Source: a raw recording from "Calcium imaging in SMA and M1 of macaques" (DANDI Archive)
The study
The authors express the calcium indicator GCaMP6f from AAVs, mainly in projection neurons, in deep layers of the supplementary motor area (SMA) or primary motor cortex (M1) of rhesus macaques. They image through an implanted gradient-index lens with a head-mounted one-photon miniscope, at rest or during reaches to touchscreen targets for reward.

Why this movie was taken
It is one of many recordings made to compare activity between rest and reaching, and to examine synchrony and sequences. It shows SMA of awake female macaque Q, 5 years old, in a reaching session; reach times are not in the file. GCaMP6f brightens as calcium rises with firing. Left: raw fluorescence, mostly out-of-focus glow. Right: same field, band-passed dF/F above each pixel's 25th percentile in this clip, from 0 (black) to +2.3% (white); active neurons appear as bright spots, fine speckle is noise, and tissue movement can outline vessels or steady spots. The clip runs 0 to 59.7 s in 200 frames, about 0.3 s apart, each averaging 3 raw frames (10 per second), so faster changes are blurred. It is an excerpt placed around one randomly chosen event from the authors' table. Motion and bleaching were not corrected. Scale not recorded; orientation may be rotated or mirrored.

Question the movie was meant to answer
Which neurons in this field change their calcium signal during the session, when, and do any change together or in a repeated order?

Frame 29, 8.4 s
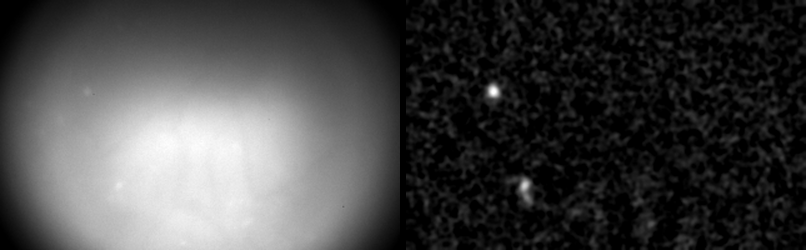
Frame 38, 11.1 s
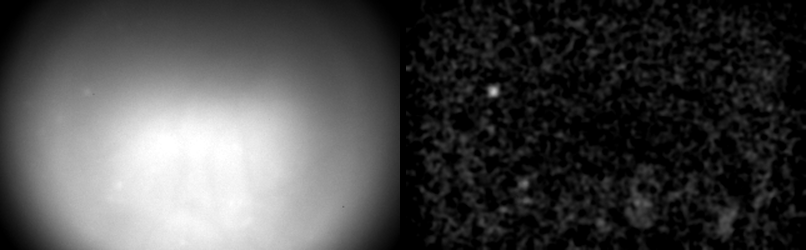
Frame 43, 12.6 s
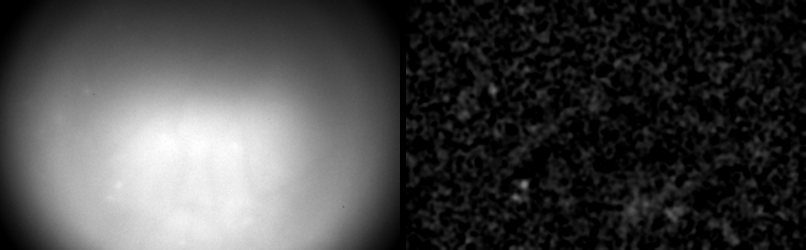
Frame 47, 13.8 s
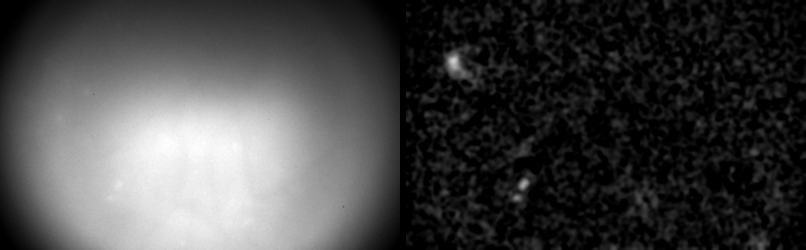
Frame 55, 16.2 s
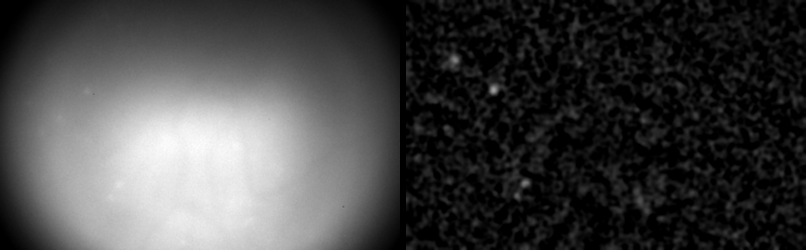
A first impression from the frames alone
The B/D neighbourhood becomes active about 1-2 s before each strong E bout that starts from silence. Seen: the patch below B swells at 6.6-6.9 s before E's 8.1 s onset, at 17.1-17.4 s before 18.0 s, and at 44.7 and 45.6 s before 47.4 s. D and B brighten at 31.2 and 31.8 s before E's 32.7 s onset. The notes rejected a fixed order because they pooled all E bursts, including re-bursts on uncleared calcium (for example 9.9 s, where the patch follows E). If only bout starts from near baseline are counted, the lead holds four out of four times. Inference: local activity may precede recruitment of E, or both may follow a preparatory signal in SMA. The lead is not sufficient, because B's activity near 13 and 28 s was not followed promptly by an E bout, and E's weak rise near 16 s lacks a clear precursor. The category was also chosen after seeing the data.

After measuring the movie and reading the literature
Does a cell cluster lead neuron E's bursts?
In one minute of imaging of one monkey's supplementary motor area, some source in a small patch brightened 0.9 to 2.7 seconds before each of four bursts of a brighter neuron from near-silence, but the source differed between bursts, the claimed 1 to 2 second lead held in only one or two of the four bursts first named, and whether this is more than coincidence or shared task timing is not settled.

The claim needs three tests that this material cannot supply: the whole recording, a preset silence rule on fresh data, and alignment to target times. What can be tested is one minute with four or five E starts.

As written, a lead of 1-2 s before each of four bursts from silence, the claim fails: 2 of 4 at moderate thresholds, 1 of 4 at a strict one. One burst (18.0 s) did not start from silence, since E had risen at 15.9 s, before D and the patch. Neuron B rises in the same frame as E at 8.1 s.

The brightenings themselves are real. The patch below B swells by 0.5-0.9 % at 6.9, 10.2, 17.1 and 44.7 s against noise of 0.09 %, in the raw panel as well, with lateral shifts of at most about one pixel and little change after motion correction. Frame averaging cannot create leads of 0.9 s, though it hides finer order.

A narrower statement survives. Taking 15.9 s as the true start, some member of the cluster precedes 4 of 4 starts by 0.9-2.7 s: P2, then D, then B, then P2. Six of eight cluster onsets during E's silence are followed by E within 3.3 s, two of eight within 1-2 s. The pooled statistic gives p 0.03 for the claimed starts, and for the substituted start 0.11 or below 0.01 depending on window. Corrected over my choices of start and window it is 0.043, and 0.091 when single cells are included. Distant pools do not show it for the claimed starts (0 of 495). Against it, P2 alone leads only 2 of 4 true silent starts, the other sources are at chance singly, and the patch follows E at 9.9 s.

In a rest clip of the same animal, probably at the same site (cell-map correlation 0.77), the likely E starts four bursts with no pool source above threshold beforehand; a sub-threshold pooled statistic was p 0.038 in one window and 0.19 in the other. Cell identity there is inferred. The other reaching clip shows another field.

The nearest opened paper is the source: it reports multi-cell sequences with steps up to 2 s in this animal's SMA, unrelated to distance and changing between segments, and considers them unlikely to be local interactions. A neuropil lead of about 2 s is known around striatal interneurons, a different arrangement. What might be new is only a pooled lead with changing members.

I favour coincidence among separate sources sharpened by pooling (about 60 %), then shared task drive (22 %), a local lead (12 %) and artefact (6 %). Times are seen; causes are inferred and untested.

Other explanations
1. Shared task drive, local cells responding at one point in a trial and E later (about 22 %). For: 34 % of monkey Q SMA cells are task-modulated; pooled lead in the reaching clip, no threshold-level one at rest; B and E rise together at 8.1 and 18.0 s. Against: leads are irregular; target times are absent, so untested. 
2. A local lead, P2 lobe or its neuropil recruiting E (about 12 %). For: P2 precedes 8.1, 18.0 and 47.4 s; p 0.00-0.04 alone. Against: no P2 rise before 15.9 or 32.7 s; P follows E at 10.2 s; E is about 110 px away; the authors judge sequences of up to 2 s unlikely to be local interactions. 
3. Motion, focus or cross-talk (about 6 %). For: B and P fall together near 33.5 s; axial movement cannot be excluded. Against: small lateral shifts, same result after correction and unmixing, compact patch. 
Processing: the right panel's 25th-percentile baseline, rectification and band-pass could distort it, but the raw panel gives the same events. Averaging to 0.3 s hides order within a frame (B and E at 8.1 s) but cannot create leads of 0.9 s or more. Depth projection through a one-photon lens can merge sources, so P1/P2 may be out-of-focus cells or neuropil. Excerpting around one event leaves four starts and is the main weakness.

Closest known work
Nearest: PMC12192352 (opened): same animal, area and indicator; statistically tested sequences of two or more cells, steps up to 2 s. Differs: fixed cell order on deconvolved events over 10 min, not a pooled neighbourhood before bouts from silence. Left as new: only the possible many-to-one lead with changing members, in one clip. 
PMC6338468 (opened at passages): in mouse striatal cholinergic interneurons, neuropil around a soma rises on average from 2 s before somatic events (44 pairs). Same: diffuse signal leading a cell in one-photon endoscopy. Differs: species, area, and that neuropil surrounds the same soma; this patch is about 110 px from E. 
PMC6112854 and PMC6048147 (abstracts only): preparatory activity in monkey motor cortex, and preparation-related activity in SMA and motor cortex; general support for a shared signal. 
PMC8211867 (abstract only): dendritic calcium imaging in macaque motor cortex; no lead described there.

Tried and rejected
Lateral motion as the cause: rejected. rec_16120165: vessel layout differs, not usable. rec_16120170: cell map correlates 0.77 at (-26,+22) near E and 0.53 at (-26,+17) near B; mean-image matches were weaker (0.43 or less in the cell regions) and at other shifts near E, so identity is likely, not certain. There the pooled statistic gave p 0.038 for 1-2 s and 0.19 for 0.4-3.2 s, which slightly favours the lead, but no pool member reached 3.5 MAD; one alternative D position did (3.8 at 21.8 s, before one of four starts). The expected repeat was thus not obtained, and the rest clip cannot close the question because the patch could lie out of focus or be silent. Activity after E starts is at chance. First script failed on an import. Other animals' movies not opened because this trio cannot exist there.

